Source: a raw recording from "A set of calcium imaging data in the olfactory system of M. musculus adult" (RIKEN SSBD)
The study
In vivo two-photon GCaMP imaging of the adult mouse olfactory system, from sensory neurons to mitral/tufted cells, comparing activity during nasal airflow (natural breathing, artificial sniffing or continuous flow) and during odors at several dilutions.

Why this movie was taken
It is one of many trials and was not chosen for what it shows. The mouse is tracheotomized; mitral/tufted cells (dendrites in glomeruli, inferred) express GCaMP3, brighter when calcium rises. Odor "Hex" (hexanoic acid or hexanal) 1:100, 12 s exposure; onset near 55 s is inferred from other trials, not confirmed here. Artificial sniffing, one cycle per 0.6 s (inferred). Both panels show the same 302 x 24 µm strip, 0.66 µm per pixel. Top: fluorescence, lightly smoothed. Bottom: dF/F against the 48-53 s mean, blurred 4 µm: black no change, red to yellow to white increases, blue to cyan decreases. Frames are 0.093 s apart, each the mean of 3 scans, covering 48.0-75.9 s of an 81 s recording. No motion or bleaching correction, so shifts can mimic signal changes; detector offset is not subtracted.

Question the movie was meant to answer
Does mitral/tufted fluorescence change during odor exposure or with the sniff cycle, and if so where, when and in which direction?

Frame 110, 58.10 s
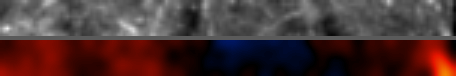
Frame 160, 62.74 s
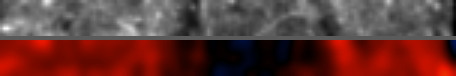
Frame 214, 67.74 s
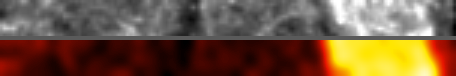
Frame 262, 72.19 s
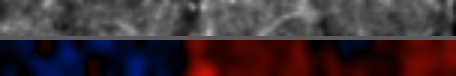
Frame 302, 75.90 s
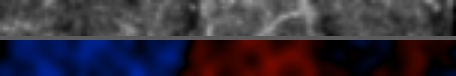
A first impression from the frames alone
Neighbouring glomeruli keep opposite after-effects, each changing both calcium floor and sniff swing. After the odor the first territory sits 6-8% below reference with a smaller swing than before. The middle tufts sit above reference and swing more than they did at baseline. The change of sign falls at the main gap and is visible from 69.50 s to 75.90 s. Floor and swing move in the same direction in each glomerulus, which suggests a changed gain on airflow input rather than only an added offset. Adapted or inhibited axons on one side and released inhibition on the other could do this. The repeats show the opposite floors.

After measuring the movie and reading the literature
Odor leaves neighbouring glomeruli changed in opposite directions
In four of four repeats in one field, after a 12-second odor one patch of smell-circuit output dendrites in a mouse dims and follows each artificial sniff about a third less strongly, while the patch beside it brightens for a few seconds as the odor ends and follows the sniffs more strongly, with a delay.

What could not be tested comes first: there are no odor-free trials, no structural marker, no airflow trace and no axon-terminal recordings, so cause and mechanism are open, and the counts concern two territories in one field, four trials.

In this strip of mouse olfactory bulb, mitral/tufted dendrites form several territories, presumably glomeruli. The left one beats with every artificial sniff, beats harder and higher during odor, and ends 3-7.5% below its starting brightness (4/4 trials). Its sniff amplitude falls by about a third or more in 4/4 (each p <= 0.0008), mostly through lower peaks, as expected if each puff of air drives the dendrites less.

The middle territory is flat or slightly suppressed during odor, rises at 67.2-68.0 s as the left collapses, then decays (4/4). This resembles an OFF response rather than a kept floor. Its weak sniff rhythm arrives about 0.2 s after the left's and grows in 4/4. Only two trials are significant alone, and one earlier estimate showed little change in trial 15, but the pooled test gives p < 0.0002 and is null at four other frequencies.

Do floor and rhythm move together because gain changed? Partly. At matched mean level the left's sniffs are smaller on the odor fall than at baseline or on the odor rise, in 4/4, though from few independent sniffs. So lost drive is not merely a consequence of the low floor. The right territory stays raised after odor without an enlarged rhythm, so no universal floor-swing rule holds. For the middle, changed gain and added late input cannot be separated.

Could processing have made this? Averaging three scans at this slow rhythm affects all epochs alike. The dF/F reference sets the sign of the floors, but the swing changes come from the gray panel. Black-level subtraction roughly doubles relative values without changing swing ratios; clipping is negligible. The excerpt ends at 75.9 s, so recovery is not seen. A lateral shift of 0.5-1 um follows the odor; registration changes nothing, but axial movement may contribute to the small floors. Lingering odor could shape the middle's rise; post-odor transients were ascribed to incomplete clearance elsewhere (PMC6597857).

The nearest opened paper (PMC4585128) shows reduced odor responses of M/T glomeruli after long odor; OFF responses are known in bulb interneurons (PMC3578271). What remains is the opposite change of odor-free sniff responses in neighbours, which the unreadable source paper may already show. Terminal imaging, a structural marker and odor-free trials would decide.

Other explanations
1. Focus change or tilt as main cause: about 10%. For: a 0.5-1 um lateral shift follows the odor, correlation falls, and there is no structural channel. Against: registration changes nothing; pure brightness scaling would change swing by only the floor's few percent, but swing changes by about -30 to -44% (left) and up to about +100% (middle). Axial movement may still contribute to the small floors.

2. Indicator nonlinearity plus additive offsets: about 10%. For: left swing rises with mean across post, baseline and odor, close to one line. Against: matched-level swing is lower on the fall than on the rise in 4/4, and the right territory breaks the rule. A slow odor pedestal could produce some of this hysteresis.

3. Bleaching or drift: about 3%. Opposite signs in one strip; left baseline brightness shows no steady decline between trials (0.285, 0.256, 0.259, 0.276).

4. Optical spill from neighbours: about 3%. The middle lags the left; the bright right territory is near baseline at 73-76 s in 4/4 (+0.8 to +11% gray) while the middle is still raised (+7 to +12%). This is not decisive for trial 12, where both are +11-12%.

5. Lingering odor or altered airflow at valve switching: about 15% for the middle rise, less for the left. Opposite signs do not exclude it; no odor or airflow trace.

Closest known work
Nearest: PMC4585128 (opened, passages). M/T GCaMP2 glomeruli respond less to the same and a similar odor for minutes after 30 s of odor, attributed to reduced peripheral input. Same: post-odor loss of drive in M/T glomeruli. Differs: odor test pulses, not odor-free sniff swing; no opposite neighbour. What is left as new is only the opposite change of odor-free sniff swing in two neighbouring territories.

PMC3578271 (opened, passages): OFF calcium responses timed to odor offset. Differs: juxtaglomerular interneurons, no sniff-locked swing.

PMC5719977 (opened, passages): mitral cells adapt to about half during a continuous background odor and respond differently to odors on it. Differs: responses during odor.

PMC8474650 (opened, passages): M/T adaptation arises partly in the bulb. Differs: repeated odor pulses.

PMC6597857 (opened, passages): artificial inhalation imaging, clean-air responses and suppression; small post-odor transients ascribed to incomplete clearance, which supports rival 5.

PMC7378796 (opened, passages): sniff-locking without odor.

PMC4672005, PMC8127944, PMC8275716, PMC5179112 (opened, passages): no matching after-effect in the passages read.

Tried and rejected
- One floor-to-swing rule: rejected by matched-level hysteresis in the left, 4/4, and by the right territory.
- Middle swing as noise or broadband rise: rejected, off-frequency controls null, although 2/4 trials are not significant alone.
- Lateral shift as the cause: rejected, registration leaves values unchanged.
- Middle swing as spill from the left: rejected by the phase lag.
- Middle after-effect as lasting as the left: rejected for level, which decays; its swing is still raised at 72-76 s.
- 3-scan averaging, blur, baseline choice: see report; cannot create opposite swing changes.
- Axial focus cannot be fully excluded.

Measurements against the reading: trial 12 left floor only -3%; middle swing p = 0.28 and 0.12 in trials 12 and 15; in an earlier estimate trial 15 middle swing was barely changed (0.020 and 0.006 before, 0.019 and 0.021 after); weak within-epoch correlations in the middle; lateral shift and lower image correlation.

